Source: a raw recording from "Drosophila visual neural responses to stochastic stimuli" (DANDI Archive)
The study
The authors image neurons of the motion-detection circuit in the optic lobe of living fruit flies during visual stimulation. They alter ion channel expression in single cell types to ask how the timing of excitatory and inhibitory inputs to the direction-selective T4 and T5 cells relates to the speed tuning of motion detection.

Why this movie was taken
It is one of many recordings of responses to visual stimuli, not chosen for what it shows, and may be uneventful. This is a female control fly with no manipulation listed; other flies in the set have altered channels in Mi1. Mi1 neurons, excitatory medulla inputs to T4, carry GCaMP6f (brighter when calcium rises), imaged by two-photon microscopy (930 nm). One greyscale fluorescence panel. The excerpt lasts about 60 s (195 frames, about 0.31 s apart, each an average of 4 raw frames), so faster changes are blurred. Times assume 13 Hz; the file's series header says 3 Hz, taken to be an error. The stimulus shown during the clip is not stored, and the scale is not recorded. Frames appear already motion-corrected (black margins and jumps possible); contrast is fixed. Horizontal stripes or uniform background flicker are probably stray stimulus light. The picture may be rotated or mirrored.

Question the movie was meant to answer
Does the calcium signal of control Mi1 neurons change during a visual-stimulus session, and if so, where and when?

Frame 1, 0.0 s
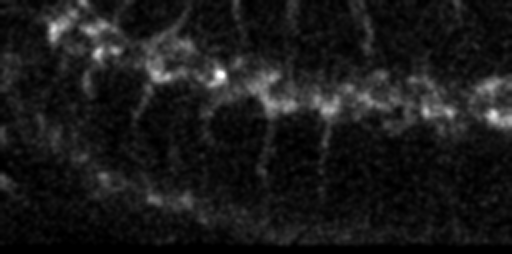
Mi1 neurons repeat about once per visual column across the medulla, so this plane cuts through a row of neighbouring cells, each sampling an adjacent point in space. From other work, each Mi1 runs a thin process through the medulla, receives input in layers M1 and M5 and sends output in M9-10. It is an ON cell: brightening hyperpolarizes L1, whose glutamate inhibits Mi1, so Mi1 depolarizes and admits calcium, although GABA-gated inhibition also shapes this ON response (PMC6845231). Its cholinergic output in M10 excites T4 dendrites (PMC5435463), and the timing of that input relative to inhibition helps set T4 speed tuning. The control recording asks how Mi1 calcium follows the visual stimulus when its channels are unaltered.

Here the Mi1 arbors form a nearly continuous synaptic layer of clumped, column-like tufts, with thin neurites leaving both faces. In another control fly of this set a compact tufted layer lies between a broad terminal band and processes running on outward, so this row is probably M5 and the fainter, curved band probably the M9-10 terminals, partly out of focus. M1 with its cell-body fibres is less likely but not excluded.

GCaMP6f is brightest in small spots within several tufts, probably varicosities, and dim in the neurites. One frame cannot separate high calcium from dense membrane or strong expression, so this is the baseline, and whether any column is responding remains open.

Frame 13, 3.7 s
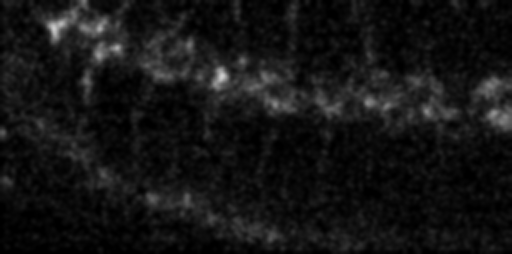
Mi1 columns at one end of the row brighten together for about a second, but nothing is shared by the whole row. The brightest varicosity dips at 0.3 s, jumps to a peak at 2.5-2.8 s, about 30% above its usual level, and is dim again by 3.4-3.7 s. A pair of varicosities and the first tufts rise with it until 3.1 s, as do the neurite below it and spots in the deeper band, while the middle and far tufts stay dim. A brief ON input shared by neighbouring columns, releasing them from L1 inhibition, could raise calcium in both layers like this. But a process above a middle tuft brightens too although that tuft does not, so focus or tilt at this end may explain it.

The fall at 3.7 s is probably mostly tissue movement. The ring-like tuft beside the brightest varicosity dims together with its neurites, and the slanting process below it gives way to a faint, straighter one, while the curved deeper band stays visible. Calcium cannot swap which stretch of neurite is in view, but a small shift in depth, from the living fly's brain moving, can. A genuine calcium decline may be mixed in, so I would not call this fall an OFF response.

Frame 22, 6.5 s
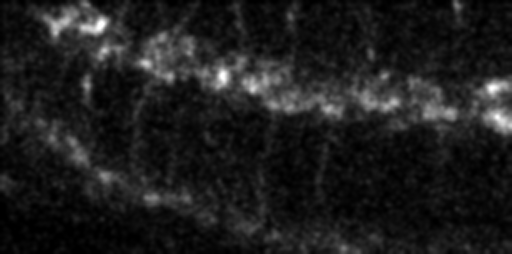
The two ends of the Mi1 row change in opposite directions, so a shifted or tilted brain explains most of this interval better than a visual response does. The slanting neurite below the ring-like tuft is back by 4.3 s, then fades and returns, which supports the earlier reading that the 3.7 s loss came from a depth shift.

The main varicosity does not recover with that neurite. It falls to about half its usual level at 4.6 s, partly recovers by 5.5 s, dips at 5.8 s and is back near its usual level only by 6.2-6.5 s, so real calcium change in one column may be mixed in. Meanwhile the far-end tuft brightens by 4.3-4.6 s and keeps rising, and the first tufts and deeper band are bright at 4.9-5.5 s, while the paired varicosities stay dim. Local input at the far end could do this, although that tuft's changed outline means the new plane contributes.

At 6.5 s most tufts brighten together while the spaces between stay dark, arguing against stray light. A shared ON input could do this, but one frame after a dimmer 6.2 s is not enough.

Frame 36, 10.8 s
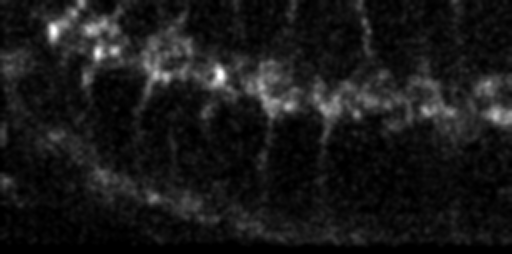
Most of the Mi1 row stays brighter from 6.5 to 10.8 s, so the rise that began at 6.5 s is sustained, not a single-frame event. Through 9.5 s the middle tufts are about 40% brighter than just before 6.5 s and the tuft next to the far end more than 50% brighter, while the paired varicosities and the deeper band hardly change. Shared ON input could hold calcium up: in other work Mi1 answers a 5 s flash with a transient that settles to a plateau within 2 s (PMC6845231). But one end of the row does not join at first, and its usual structures are out of view, so tilt toward the far half is a strong alternative.

The main varicosity gives no clear response of its own. It is dim at 7.1-8.0 s, then wavers around its usual level from 8.3 s, well below its peak near 2.5 s.

By 10.2-10.8 s, the first tufts change outline and the paired varicosities sharpen, while different stretches of neurite come into view on both faces, the deeper band fades and the far-end tuft dims. Brain movement explains these together. Yet most middle tufts keep their brightness through this change of plane, which the earlier plane alone does not explain. At 10.8 s neurites visibly join several tuft bases, consistent with Mi1 processes linking the arbor layers.

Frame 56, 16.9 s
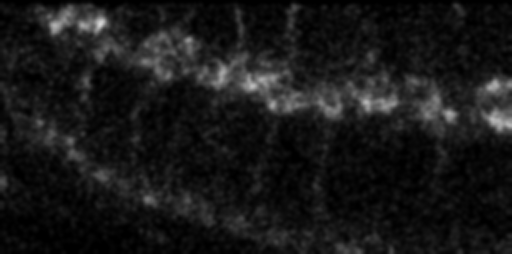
Most Mi1 structures dim together at 11.4 s, ending the raised level that began near 6.5 s, and from 15.7 s the brain moves again. In one step the middle and far tufts, the main varicosity and the deeper band lose about a quarter to a third of their signal, and most of the row stays low until 15.4 s, while its outlines and neurites remain recognizable. ON input ending across many columns would lower both arbor layers this way, but a small change of depth could too, so I would not yet call it an OFF response.

One tuft goes the other way. The first tuft peaks at 11.7 s, about 70% above its usual level, and decays by 12.9 s, while the pair beside it peaks at 11.1 s and again at 12.6 s. Brief ON input to one column fits, and this is the clearest single-column candidate so far, but it is seen once. The main varicosity's rise at 13.8 s is shared by the pair, its own neurite and the deeper band, so focus is as likely there.

From 15.7 s the tufts of the far half brighten. By 16.9 s the pair and the main bright spot are gone, the neurite under the ring-like tuft has faded, middle tufts look denser and a faint process appears below a tuft near the far end. Such a swap of structures suggests a new depth, not falling calcium.

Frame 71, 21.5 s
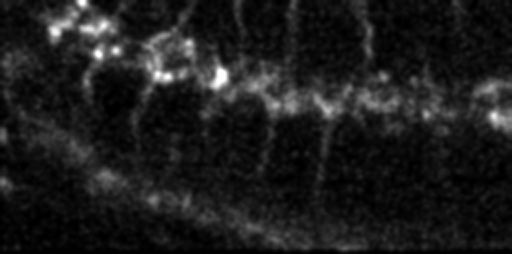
The brain is drifting back toward its earlier depth, and some Mi1 columns may also be gaining calcium. At 17.2-18.2 s the far half of the row is still bright while the pair and ring-like tuft stay dim. From 19.1 s the far tufts fade as the neurites beneath the ring-like and middle tufts return, and the main varicosity, seen briefly at 17.8 s, is bright again by 19.4-20.0 s. The whole row dips at 20.3 s, then the paired varicosities and the ring-like tuft's outline sharpen. Recovery of the same structures supports the earlier reading that their loss at 16.9 s was movement, not calcium falling.

By 21.5 s the first tufts, the pair, the ring-like tuft's lower varicosities and the main varicosity are brighter together, most steeply from 20.9 s, while the middle tufts change little and the tuft next to the far end becomes fainter. Neighbouring columns sharing ON input could do this, and it is a good candidate for a multi-column response. But neurites on both faces sharpen as well, so better focus at that end, perhaps from a tilt of the tissue, explains at least part. A rise that outlasts the movement would favour calcium.

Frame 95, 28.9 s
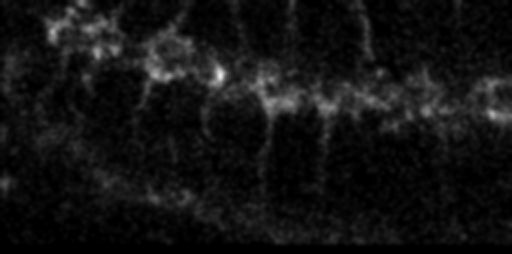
The Mi1 columns at one end of the row stay bright for about 6 s, so the multi-column rise continues past 21.5 s, peaks at 22.2 s and ends near 27.4 s. At 22.2 s the first tufts, the pair and the ring-like tuft's lower varicosities reach about 1.4-1.8 times their usual level, while the middle and far tufts stay near theirs. Sustained ON input to neighbouring columns could hold calcium up this long. However, the neurites beneath the pair and the ring-like tuft gain nearly as much, as does a process above a middle tuft that does not brighten itself, so a focal position held by the brain fits at least as well.

Within this period the columns do not move as a unit. The main varicosity dims at 22.5 s, peaks at 24.0 s, drops by 24.6 s and then holds a lower plateau until 27.1 s. Spots in the deeper band brighten sharply at 25.5 s, together with the pair, and fall back by 26.2 s. Brief calcium entry in the deeper layer could produce this, or a passing plane.

The end is regional. From 27.4 s the pair dims together with the neurite beneath it, and by 28.9 s the deeper band is fainter, another thin process shows near the first tufts, and a curved neurite appears below the main varicosity, which has shrunk to a narrow crescent. Middle-tuft neurites persist, consistent with tissue tilt or drift rather than a row-wide fall in calcium.

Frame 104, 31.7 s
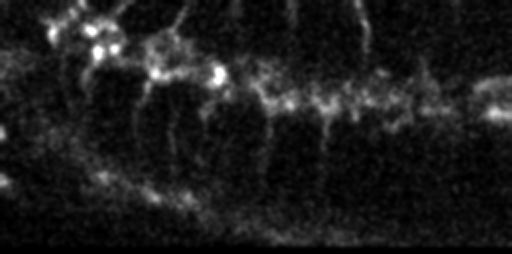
Several Mi1 columns at one end of the row brighten abruptly, another strong candidate for a multi-column calcium response, much like that at 22.2 s. Through 30.8 s the row changes little beyond flicker. Then the paired varicosities, the ring-like tuft's lower varicosities and the main varicosity step up at 31.1 s and climb until 31.7 s, when the far-end tuft and spots along the deeper band are brighter too, while the middle tufts change little.

The ring-like tuft keeps much the same outline, and the gaps between neurites stay dark, so stray light is unlikely. Shared ON input could raise calcium in both arbor layers, if the deeper band belongs to these cells. However, the neurites below the ring-like tuft and the main varicosity rise in about the same proportion as the varicosities, and a thin process appears that was only faintly visible before, so focus still contributes.

The pair also brightened near 11.1 and 22.2 s. A stimulus repeating about every 10.5 s, or periodic brain movement, could explain this; another rise near 42 s would support recurrence, but not separate the two.

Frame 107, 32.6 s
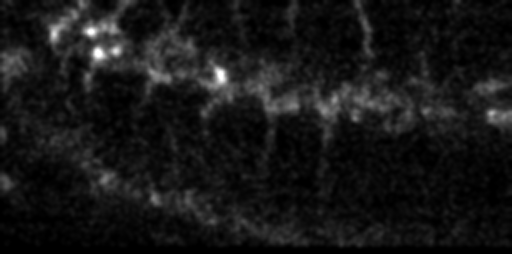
The Mi1 columns that brightened together at 31.7 s are already fading, but unequally, so the event was brief rather than a sustained shared calcium rise. The ring-like tuft's lower varicosities fall stepwise through 32.6 s, the main varicosity shrinks to a narrower spot, and the bright spots in the deeper band and the far-end tuft also dim. The paired varicosities stay bright, with only the smaller one clearly weaker by the end.

A decline over about 1 s suits calcium being cleared after a short ON input, with GCaMP6f's own decay slowing what we see. Loss in both arbor layers would fit that if they belong to the same cells. But the thin process near the ring-like tuft is nearly lost by 32.0 s, the neurite beneath the tuft fades, and its outline becomes diffuse, so depth probably changed too. The quick fade differs from the rise near 21.5 s, which lasted several seconds, weakening my suggestion that one stimulus repeats about every 10.5 s.

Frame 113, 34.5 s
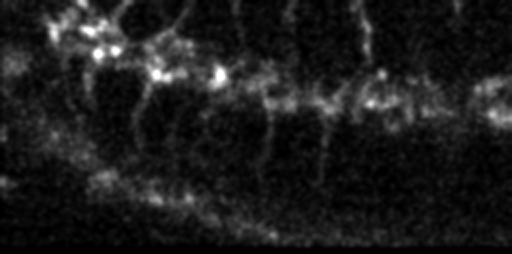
Several Mi1 columns brighten again over 34.2-34.5 s, with much the same set of structures as at 31.7 s. Until then their signals only waver: the first tufts and the ring-like tuft's lower varicosities rise at 33.5 s and fall at 33.8 s, and the pair dips at 33.8 s. The rise is staggered. The pair and the deeper band's spots are already bright at 34.2 s, and at 34.5 s the ring-like tuft's lower varicosities and the main varicosity jump, along with spots in a tuft nearer the far end.

A brief ON input shared by these columns could do this. However, the neurite under the ring-like tuft goes from a short, straight piece at 33.8 s to a long, curved one, and the processes on the opposite face sharpen. Calcium could brighten a neurite, but it would not change its visible course, so returning focus probably contributes much of the rise. That weakens my reading of the 32.6 s fade as calcium clearance. The far-end tuft's ring outline, clearer from 33.2 s, also suggests a depth change.

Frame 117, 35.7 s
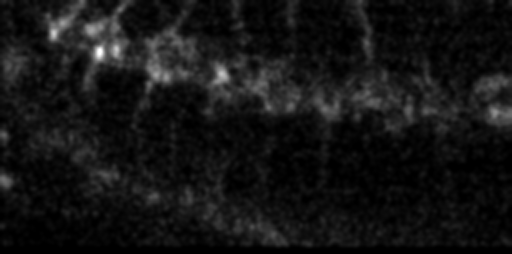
The Mi1 columns that brightened at 34.5 s dim again in about 1 s, and the ring-like tuft shows why calcium and movement are hard to separate here. Its lower varicosities lose about a quarter of their signal in one step at 34.8 s, hold at 35.1 s and have lost about a third by 35.4 s. The neurite beneath them shortens at 35.1 s and has regained much of its curved course by 35.4 s, yet it is about a quarter dimmer than at 34.5 s. A brief ON input ending, followed by calcium clearance and GCaMP6f decay, would lower tuft and neurite together, so clearance remains possible. A small depth shift would do the same, and small varicosities slip out of focus more easily than a neurite.

The columns don't fall together: the main varicosity dips at 34.8 s, recovers at 35.1 s and fades at 35.4 s, while the paired varicosities hold until 35.4 s.

The last step at 35.7 s looks mostly like movement. Tufts along the whole row dim and blur, neurites toward the deeper band fade, and the first tufts change outline. That argues for a new depth rather than a shared OFF response.

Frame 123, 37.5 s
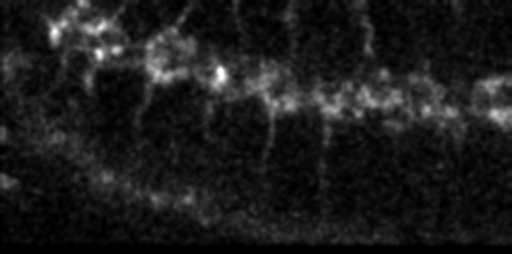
Mi1 tufts along much of the row are brighter by 37.5 s, a rise that, unlike those at 31.7 and 34.5 s, includes the middle tufts, but returning focus probably explains a good part of it. The paired varicosities stay bright at 36.0 s, fade from 36.3 s through 36.9 s and recover only partly by 37.2-37.5 s. The ring-like tuft's neurite breaks up over 36.3-36.6 s and regains its course from 36.9 s, as the tuft's lower varicosities brighten and its ring outline sharpens. This return supports movement as the cause of the blurring at 35.7 s.

The main varicosity is dim from 35.7 to 36.6 s and recovers by 36.9 s, while the pair is still dim, so the columns do not rise as one unit. Staggered ON input or tissue tilt could produce that order.

The rises at 31.7, 34.5 and now 37.2-37.5 s are about 3 s apart. A repeating stimulus or rhythmic brain movement could set this spacing; another rise near 40 s would strengthen the rhythm without identifying its cause.

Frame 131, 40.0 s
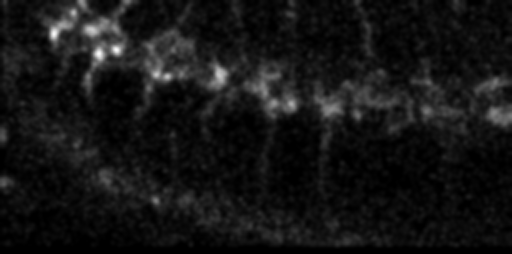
The Mi1 row shows no shared calcium rise near 40 s, so the 3 s rhythm I suggested gets little support. Its tufts instead waver: many dim at 38.5 s, several recover at 38.8 s, many dim again at 39.1 s, and the first tufts, the paired varicosities and the main varicosity are bright at 39.7 s. At 40.0 s the pair stays bright while the main varicosity weakens, and the middle tufts and the ring-like tuft's upper outline are dimmer than at 37.5 s.

The recoveries at 38.8 and 39.7 s are only about 0.9 s apart. The neurites below the ring-like tuft and the main varicosity change length or course, so brain movement probably drives much of this. One dip is less clear: at 39.1 s the pair and main varicosity fade while the neurites beneath them remain visible. A brief calcium fall could contribute, but small varicosities also leave focus easily.

By 40.0 s the neurite beneath the pair is brighter too, so the difference between the two ends suggests tilt, with local ON input to the first columns still possible.

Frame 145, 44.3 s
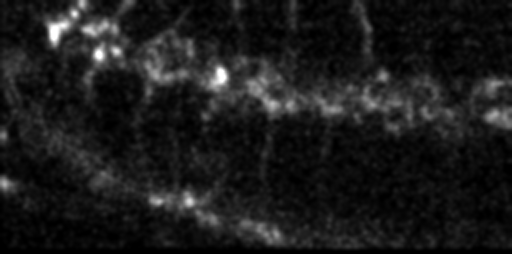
Two neighbouring Mi1 columns give one of the best candidates for a local calcium response. The main varicosity, weakest at 41.2 s, brightens by 41.8 s; the ring-like tuft's lower varicosities jump at 42.2 s, peak at 42.5 s near twice their usual level, and are back by 43.1 s as the main varicosity drops too. The paired varicosities, which peaked at 41.2-41.5 s, weaken during the rise, and the middle tufts do not join. The ring-like tuft's neurite keeps nearly the same course throughout, so a large depth shift is less likely than before. Brief ON input to adjacent points in space could do this, with GCaMP6f following over about a second. Nearby neurites brighten too, as calcium spreading along them or a tilt favouring these columns would predict.

A rise near 42 s was what a 10.5 s recurrence predicted, and the pair is bright just before it, so support is partial.

Most of the row dims at 43.1 s, while the deeper band's spots stay bright. By 44.3 s the main varicosity and first tuft brighten, while the ring-like tuft's lower varicosities stay dim and its neurite fades. The deeper band sharpens into still brighter spots and ring outlines emerge toward the far end, so movement probably explains much of this last change.

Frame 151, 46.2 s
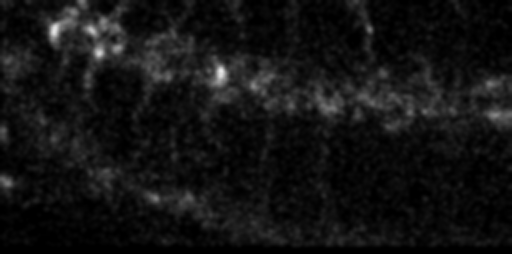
Mi1 signals settle lower across most of the row, but not as one shared calcium fall. The ring-like tuft and the deeper band fade first, mostly by 44.9 s, while the main varicosity and the pair stay bright, with some flicker, until 45.8 s. If the band belongs to the same cells, clearance of calcium in both arbor layers after a brief ON input could explain the early part. However, the ring-like tuft's neurite is lost over the same period, while processes below the main varicosity and a middle tuft become clearer, so a tilt or change of depth is at least as likely.

By 46.2 s the pair and main varicosity weaken too. The first tufts take on more open, ring-like outlines, the process below the main varicosity disappears and the ring-like tuft's neurite faintly returns. This exchange of structures points to movement rather than a shared OFF response. The tufts' quick loss of definition also supports the earlier reading that 44.3 s was largely a passing focal position.

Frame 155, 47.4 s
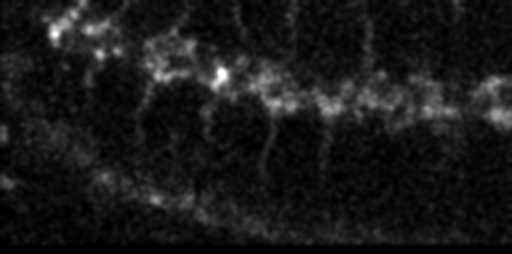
The Mi1 row regains brightness and definition within about 1 s, mainly because the brain is probably returning to an earlier depth. Recovery is staggered: the bases of the middle tufts brighten at 46.5 s, their neurites become clear by 46.8-47.1 s, and the ring-like tuft regains its lower varicosities and outline most fully at 47.4 s, as its neurite and the process below the main varicosity sharpen. Calcium could brighten these structures, but their simultaneous gain in definition favours focus or tilt. This supports movement as the cause of the 46.2 s dimming and weakens the calcium-clearance alternative I offered there.

The main varicosity is bright at 46.5 s, dimmer through 47.1 s and bright again at 47.4 s. Brief ON input to its column remains possible, but this is one step, shared with returning structures.

Neurites now leave four neighbouring tufts, roughly one each, fitting one Mi1 per visual column.

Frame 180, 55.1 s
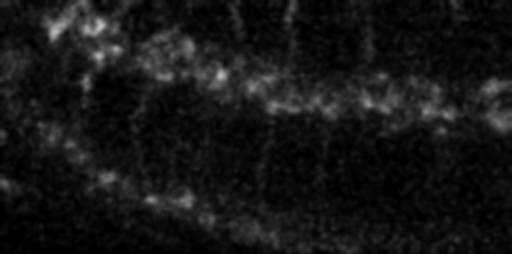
No calcium rise is shared across the Mi1 row, but the deeper band now gives the strongest local signal so far. Two of its spots, near their usual level at 53.5 s, jump by 53.8 s, peak at 54.2 s at more than twice that level and fade by 55.1 s. A fast rise and a decay over about 1 s suit brief calcium entry into Mi1 terminals after ON input, if this band is their deeper arbor. At 53.8 s most of the row, including the pair, is dim, so a general gain in focus does not explain the onset, though a plane passing through these spots could.

The main varicosity falls from 47.4 to 48.6 s, is weak at 49.5 s and again at 51.1-51.4 s, recovers by 51.7-52.0 s, then stays bright from 52.9 to 54.5 s and is dim by 54.8 s. It brightens about 1 s before the deeper spots and its neurite stays faint. The two layers could be responding in one column, but I cannot trace a process linking them.

Movement still competes. At 48.9-50.2 s the middle and far tufts are bright while the pair is mostly lost, and at 51.1 s tufts and most neurites fade together. The pair blurs at 53.8 s and is distinct again by 54.5 s. By 55.1 s the neurite beneath the pair remains clear while those of the ring-like and middle tufts are weak, consistent with tilt.

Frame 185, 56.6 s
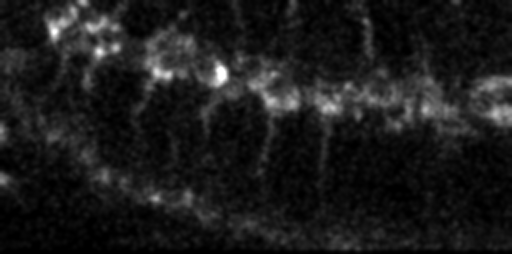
The Mi1 row recovers over about a second, mostly because a familiar plane returns, and the main varicosity is only a weak candidate for a local calcium rise. It is faintest at 55.4 s, partly recovers by 55.7 s and jumps at 56.3 s, while the ring-like tuft's lower varicosities and the first tufts stay near their 56.0 s level. Brief ON input to that column, relieving its inhibition, could do this. But the middle tufts brighten in the same step and the neurite below the varicosity begins to return, so the rise is not confined to one column. The deeper band does not brighten with it, so the deep spots of 54.2 s find no repeat here.

The wider gain at 56.6 s is probably mostly focus. The pair, ring-like tuft and middle-tuft bases brighten as neurites sharpen beneath them and the process below the main varicosity reappears, much as at 47.4 s. The shared brightening at 55.7 s, including the deeper band, has largely faded by 56.0 s, too brief to call a response.

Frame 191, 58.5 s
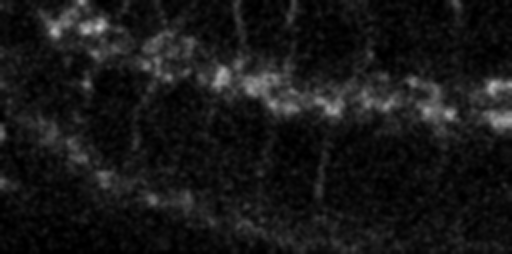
Mi1 calcium gives no shared, sustained response; brain movement probably sets most of this interval. The row dims at 56.9 s and regains almost its 56.6 s appearance by 57.8 s: the pair, the ring-like tuft's lower varicosities and the curved process below the main varicosity return together, as a revisited depth would predict.

The main varicosity largely follows the same course. It dims at 56.9 s, recovers only partly at 57.2 s, is bright again with the rest of the row at 57.8 s and fades by 58.2 s. A separate calcium rise in that column is therefore not needed to explain it, which weakens the 56.3 s candidate further.

By 58.5 s the pair is nearly lost, the ring-like tuft's base breaks into small spots and the main varicosity is broader and dimmer. Meanwhile the middle tufts lose less of their brightness, the far-end tuft resolves into two bands and neurites on the opposite face sharpen. This exchange favours tilt or drift over an OFF response.

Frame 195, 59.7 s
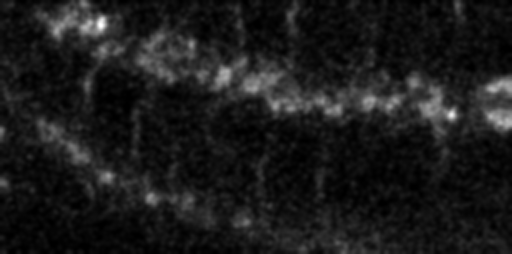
Mi1 calcium still shows no shared response as the clip ends, and the row mostly reflects the brain moving back toward an earlier depth. The pair partly re-forms by 59.1 s as the neurite beneath it lengthens, then fades again. Meanwhile a process emerges below the tuft next to the far end, the deeper band's spots sharpen and one middle-tuft neurite fades, so tilt or drift fits best.

Two small spots brighten, but neither is a good single-column candidate. A varicosity in the first tufts is bright from 59.1 to 59.7 s, and a compact spot near the far end rises over the same frames and is sharpest at 59.7 s. Both were also bright near 7 and 17-18 s, when this same arrangement of tufts was in view, so they probably belong to this depth rather than to a new ON input. The main varicosity recovers slightly at 58.8 s, then weakens from 59.4 s, more like a passing focal position.

Over this minute, local calcium changes in control Mi1 columns are possible, but none separates cleanly from movement. Without the stimulus timing or a calcium-independent marker, I can't assign any to vision.

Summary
Mi1 cells repeat about once per visual column, so this plane cuts neighbouring cells that each sample an adjacent point in space. From other work, brightening lowers L1's glutamate release, Mi1 is freed from inhibition with a GABAergic contribution (PMC6845231), its calcium rises and its cholinergic output excites T4. Over this minute the row showed no clear, repeating response shared by all columns. Much of its far half was brighter from 6.5 to 11.1 s, and most structures then dimmed in one step, the nearest thing to a shared change. Otherwise the two ends often changed in opposite directions: the near end, with the pair, ring-like tuft and main varicosity, was bright at 20.9-27.1 and 31.1-35.4 s, and the far half at 15.7-18.8 and 48.9-50.2 s. Neurites came and went with these states, as expected if the living brain tilted or moved through depth. Four smaller events resist that account better: the first tuft at 11.7 s, the ring-like tuft with the main varicosity at 42.2-42.8 s, the main varicosity at 52.9-54.5 s, and spots in the deeper band at 53.8-54.8 s. Brief ON input could explain these. The 3 s rhythm did not hold up. The exchange between the two ends did recur roughly every 10 s, but with opposite sign at each end, which suits movement better than a shared ON response.

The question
The movie answers this partly. Mi1 GCaMP6f fluorescence clearly changes, but whether calcium does is unsettled. The frames at 0.0 and 21.5 s show the first tufts, the paired varicosities, the ring-like tuft and the main varicosity brightening; by 35.7 and 46.2 s much of the row is dimmer. Because stretches of neurite are exchanged too, depth explains much of this. The best calcium candidates are local: the first tuft at 11.7 s, the ring-like tuft and main varicosity near 42.5 s, and the deeper band's spots, which more than doubled at 54.2 s. In another control fly of this set both arbor layers brightened together, by about half, for roughly 5 s in every 10 s. This row does not do that, though its stimulus may differ. Without stimulus times, no change can be assigned to vision, and weak signals elsewhere do not show that Mi1 failed to respond.

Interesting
First, calcium may vary separately in neighbouring columns. The first tuft rose and decayed within about 1.5 s while most of the row fell, and two adjacent columns rose near 42.5 s while the pair weakened. This could mean local ON input or local differences in excitability. My confidence is low to moderate. Volumetric imaging with a calcium-independent red marker, plus receptive-field mapping, would test it.

Second, arbor layers of one Mi1 may not always change together. Spots in the deeper band, probably M9-10 terminals, peaked at 54.2 s, about 1 s after the main varicosity brightened and while most of the row changed little. This could reflect layer-specific calcium entry, or simply focus, and I could not trace the connection. My confidence is low. Single-cell labelling with simultaneous imaging of M1, M5 and M9-10 would test it.

Third, the brain repeatedly left and revisited similar depths, near 6.5, 17, 49 and 59 s, with the two ends of the row changing oppositely, which suggests tilt. Muscle activity or gut movement could drive this, and a stimulus repeating about every 10 s could even pace it. I am fairly sure of the movement, not of its cause. Recording behaviour and stimulus timing alongside a structural marker, or immobilizing the proboscis, would test it.

